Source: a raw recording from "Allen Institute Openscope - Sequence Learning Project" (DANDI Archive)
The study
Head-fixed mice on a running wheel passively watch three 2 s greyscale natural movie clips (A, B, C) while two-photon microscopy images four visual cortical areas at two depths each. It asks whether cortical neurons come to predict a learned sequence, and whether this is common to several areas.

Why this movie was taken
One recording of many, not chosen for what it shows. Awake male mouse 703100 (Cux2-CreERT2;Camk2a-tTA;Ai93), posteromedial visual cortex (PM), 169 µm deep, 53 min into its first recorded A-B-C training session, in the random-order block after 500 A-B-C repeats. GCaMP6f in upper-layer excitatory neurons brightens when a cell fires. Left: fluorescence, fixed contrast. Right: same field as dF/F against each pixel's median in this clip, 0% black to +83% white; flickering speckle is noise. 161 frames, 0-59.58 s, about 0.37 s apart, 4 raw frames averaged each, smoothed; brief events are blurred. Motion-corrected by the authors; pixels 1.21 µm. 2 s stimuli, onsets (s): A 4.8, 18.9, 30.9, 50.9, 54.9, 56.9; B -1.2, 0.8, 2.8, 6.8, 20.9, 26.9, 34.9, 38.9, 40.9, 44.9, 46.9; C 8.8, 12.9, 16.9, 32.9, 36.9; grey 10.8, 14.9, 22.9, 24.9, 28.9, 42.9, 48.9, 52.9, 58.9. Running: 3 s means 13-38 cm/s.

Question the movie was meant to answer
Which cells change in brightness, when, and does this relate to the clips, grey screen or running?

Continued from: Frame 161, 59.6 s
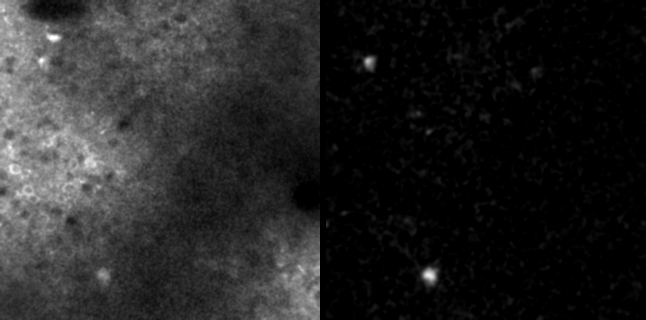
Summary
Layer 2/3 excitatory neurons of PM fire sparsely. Spikes admit calcium, GCaMP6f brightens, and the signal fades as calcium is cleared, so each flash marks a recent burst. On average three to five sources were lit at once, and the active group changed within a clip as well as between clips, so each clip runs through its own short sequence of cells.

During A, a compact upper-mid source fired at about 0.8 s, an upper-edge soma at about 1.6 s and a central soma at 1.7 to 2.0 s, in six of six presentations. During B, a central soma fired within 0.6 s in eight of the ten Bs whose onset was seen, a lower-right neuron mainly after 1.2 s (clearly in ten of eleven, though weakly at 22.3 s), and a mid-field soma at 1.6 to 1.9 s in ten of eleven. During C, an upper-left neuron peaked at 0.7 to 1.0 s, then an upper-edge soma and one right of centre at about 1.5 s, in five of five.

Grey held slightly fewer active sources than A or B and about half as many as C. One upper-left soma fired 0.4 to 1.4 s into six of nine greys (23.8, 25.7, 43.6, 50.3, 53.6 and 59.6 s), and never strongly under a clip apart from decay just after grey ended.

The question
The movie answers most of it. It shows which cells brighten and when, and about 40 of 105 bright sources, some of them parts of the same cell, repeated at a fixed moment of one stimulus more consistently than shuffled stimulus labels allowed. The A cells fired after B, C, grey and A; the early-C cell after B, grey and A; the late-B neuron after A, B and grey. Current clip content therefore explains these cells better than sequence position does. Brief, precisely timed episodes with variable size are also how V1 neurons follow repeated natural movies (PMC8397750). In two later recordings of the same field in this mouse, cells at matching positions kept these preferences for A, early B, late B and C.

The upper-left soma suggests a response to grey or clip offset, but it missed three greys, was weak in the four greys of a later session, and its match burst once under a clip in another. Running has only 3 s means, all 13 cm/s or more. The early-C cell fired in the slowest (13 cm/s) and fastest (38 cm/s) of these, so running speed does not decide whether it responds, but gain effects cannot be measured. With five to eleven trials per stimulus, no learning or prediction effect can be established.

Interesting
A central neuron burst with lit dendrites only in the two Cs that followed B (8.8 and 36.9 s), which could suggest gating by trained context. The other recordings of this mouse argue against it: a cell at the matching position fired strongly in Cs after grey, C and A, and in a fixed-order session, where every C follows B, it fired clearly in only about two of ten. A variable C response is the simpler reading.

The lower-right neuron fired a second burst 0.6 to 1.0 s into the grey that began at 48.9 s, yet was only a faint ring 1.0 s into grey at 43.9 s. Recurrent excitation or arousal could cause it. Spike inference across many B offsets, with pupil and speed, would help.

Several upper-field processes lit together at 44.7 to 45.1 s, and some of the same ones at about 19.0 and 33.5 s. Resting neurons elsewhere kept their sharpness, so a shift of the whole focal plane is not supported. They may be branches of one or a few cells lying mostly out of plane; imaging neighbouring planes would test this.

